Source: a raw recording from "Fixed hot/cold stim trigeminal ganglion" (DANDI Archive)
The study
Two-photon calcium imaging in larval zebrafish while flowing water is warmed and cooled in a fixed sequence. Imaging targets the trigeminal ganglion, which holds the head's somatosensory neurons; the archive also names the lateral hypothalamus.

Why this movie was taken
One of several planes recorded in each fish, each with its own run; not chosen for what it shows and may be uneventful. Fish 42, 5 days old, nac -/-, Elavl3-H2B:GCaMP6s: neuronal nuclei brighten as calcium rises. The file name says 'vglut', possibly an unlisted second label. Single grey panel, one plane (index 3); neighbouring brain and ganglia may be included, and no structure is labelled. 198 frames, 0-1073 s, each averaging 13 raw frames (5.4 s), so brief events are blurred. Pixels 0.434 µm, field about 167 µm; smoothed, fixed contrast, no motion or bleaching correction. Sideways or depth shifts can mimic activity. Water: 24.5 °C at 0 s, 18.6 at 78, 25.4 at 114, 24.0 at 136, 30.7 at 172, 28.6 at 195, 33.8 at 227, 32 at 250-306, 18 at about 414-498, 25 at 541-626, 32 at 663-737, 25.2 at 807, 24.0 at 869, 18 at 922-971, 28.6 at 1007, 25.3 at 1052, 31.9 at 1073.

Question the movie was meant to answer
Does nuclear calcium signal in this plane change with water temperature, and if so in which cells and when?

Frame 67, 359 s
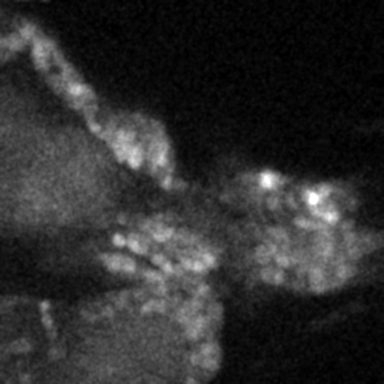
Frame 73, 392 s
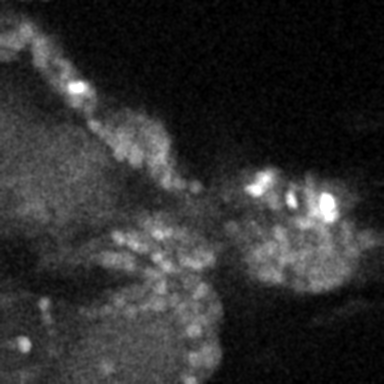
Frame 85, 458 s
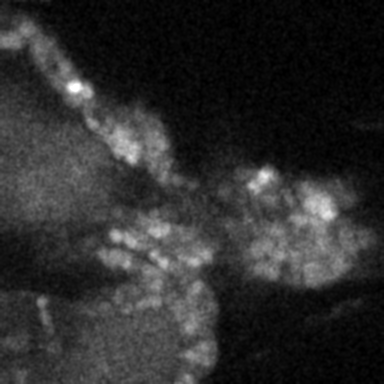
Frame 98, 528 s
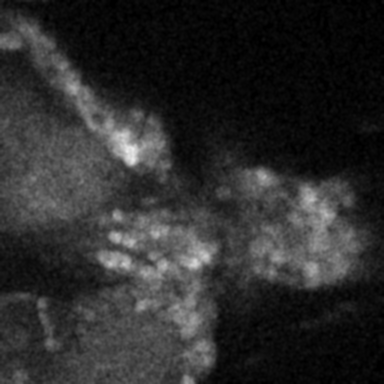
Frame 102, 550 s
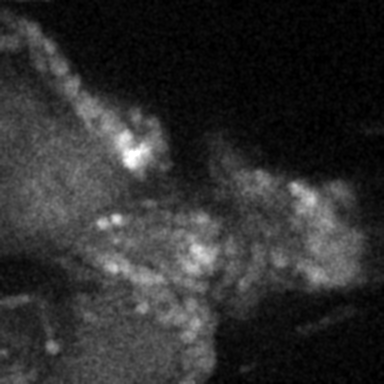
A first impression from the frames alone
Ganglion cold recruitment is strong on the drop from 32 to 18 °C but largely missing on the later drop from 24 to 18 °C, while the strip neuron answers both. Seen: at 392-425 s several outer ganglion nuclei and the nucleus between the groups are among the brightest in the field. At 915-980 s, in water equally cold, these sites stay near their neighbours apart from a brief outer flare at 948 s, yet the strip nucleus is intensely bright both times. The first cooling (24.5 to 18.6 °C) also drew only a modest ganglion response. From the listed temperatures, the mean cooling rates are similar, about 0.13 °C/s from 306 to 414 s and about 0.11 °C/s from 869 to 922 s, so rate alone is a poor explanation. Inference: ganglion output may depend on the size of the drop or on preceding warm adaptation, while the central cell responds to drops of either size. Ganglion neurons outside this plane could drive it. Response fatigue and imperfectly matched depth are alternatives.

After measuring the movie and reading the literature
Fish cold cells answer big temperature drops best
In one larval zebrafish, putative head-ganglion nerve cells brightened strongly when water fell from 32 to 18 °C but weakly when it fell from 24 to the same 18 °C, as expected of cells that report recent cooling rather than absolute cold; a brain-edge cell answered both falls, but whether it truly differs is unsettled.

Cold receptors can signal how cold it is or how much it has just cooled. The decisive test, drops of different size at one rate in random order, is absent here: size, duration and rate vary together. The same larva does, however, meet about 18 °C three times: from 24.5 °C, from 32 °C, and from 24 °C.

The ganglion half of the first observation holds. After subtracting frames matched for focal depth, 10 of 40 putative trigeminal nuclei respond to the large drop, and in 9 of those 10 the later small-drop response is less than half as big. All three other planes of this fish agree (7 of 8, 7 of 9 and 9 of 11). Neither of two other fish shows it clearly, so this is one animal. Focus does shift on cooling, but depth-matched frames show the outer nuclei in view and not bright.

Order is not a good explanation, since the first small drop, before the large one, was about as weak as the last, although in this movie it was somewhat stronger. Absolute cold is a poor explanation: among ganglion nuclei that any model fits, one that compares present water with its recent average does better in 34 of 34. The time constant is about a minute. That model over-predicts the last response in two planes and predicts this movie's second half only at r=0.47. A cooling-rate detector with slow calcium decay does nearly as well, and the large drop was about 30% faster, so the reader's dismissal of rate was too strong. What is seen is dependence on recent cooling; whether cells adapt, or calcium merely integrates rate, is untested.

The contrast with the brain-edge strip is weaker than it looked. The strip nucleus answers both drops, but in three planes it is at the display ceiling. Pixels around it that never clip show the small-drop response at about half the large one in this movie and in planes 4 and 5, and larger than it only in plane 0. The strip keeps clearly more of its response than the ganglion in 2 of 4 planes. Other medial nuclei follow the same adapting rule (40 of 42 fitted nuclei), with similar time constants. A general division between ganglion and brain is not shown.

Transient responses to cooling that then adapt are classical for trigeminal cold endings (PMC4591370). The fish result is a new case of that kind, in one animal. No paper for the dataset was found.

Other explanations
Cooling rate plus slow calcium decay (0.137 against 0.106 °C/s, for 92 against 53 s): not excluded; about 35% as a substantial contributor, overlapping the main account.

Focus shift: real, but depth-matched subtraction keeps the asymmetry in all four planes; about 10% as main cause. Depth match is imperfect at C2 (r 0.81-0.87).

Fatigue: C1 is as small as C3 overall, but main falls from 0.21 to 0.12 and C3 is over-predicted in two planes; about 10%.

Ganglion/central dichotomy (the first reader's inference): poorly supported. Medial nuclei also prefer the adapting model (40 of 42 with r>0.5, median tau 60-90 s, close to the ganglion's 60 s). Their C2 responders change 0.30→0.24 (main), 0.28→0.21 (plane 4), 0.32→0.14 (plane 5), 0.50→0.24 (plane 0). In paired tests over medial nuclei C2>C3 is not significant in any plane (p 0.13-0.72), so some difference in degree remains. For the strip nucleus itself tau is 90-120 s (360-600 s in plane 0) and absolute cold does nearly as well, but that trace is clipped.

Spontaneous or mechanical firing: outer nuclei flare at 11 s in steady water.

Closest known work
Nearest: PMC4591370 (opened), a model of mouse corneal cold-sensitive endings. Same: trigeminal cold endings fire transiently on cooling, then adapt, attributed to TRPM8 desensitisation. Differs: mammal, spikes and simulation; no ganglion somata, no two drops to one end temperature, no central cell.

PMC7657583 (opened): review stating that warm ambient temperature (40 °C) shifts TRPM8's threshold. Same: thermal history changes cold sensitivity. Differs: channel level. The primary study it cites (PMC6618937) could not be opened.

PMC9831669 (opened): mouse spinal cold circuit; nothing found on adaptation.

Left as new: only that the same dependence on recent cooling appears in putative zebrafish trigeminal nuclei in one larva. Zebrafish thermal imaging papers are recalled but were not retrievable, so even this may be published.

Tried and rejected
Whole-frame registration as a depth index, replaced by a masked index. Strip peak brightness as a measure: clipped; flank pixels used instead, which may include neighbours and were selected for not clipping. Absolute cold for the outer group: rejected. Pure cooling rate: not rejected. Hindbrain-rim control: fitted as well or better by slow absolute temperature, so not a field-wide copy of the outer-group pattern.

Processing: 5.4 s averaging cannot create a C2/C3 difference but hides brief events, and smoothing mixes neighbours. Fixed display contrast did create the strip's apparent equality and compresses C2. Lack of motion correction was handled by registration and depth matching, imperfectly. The whole recording was used, so excerpting is not a cause.

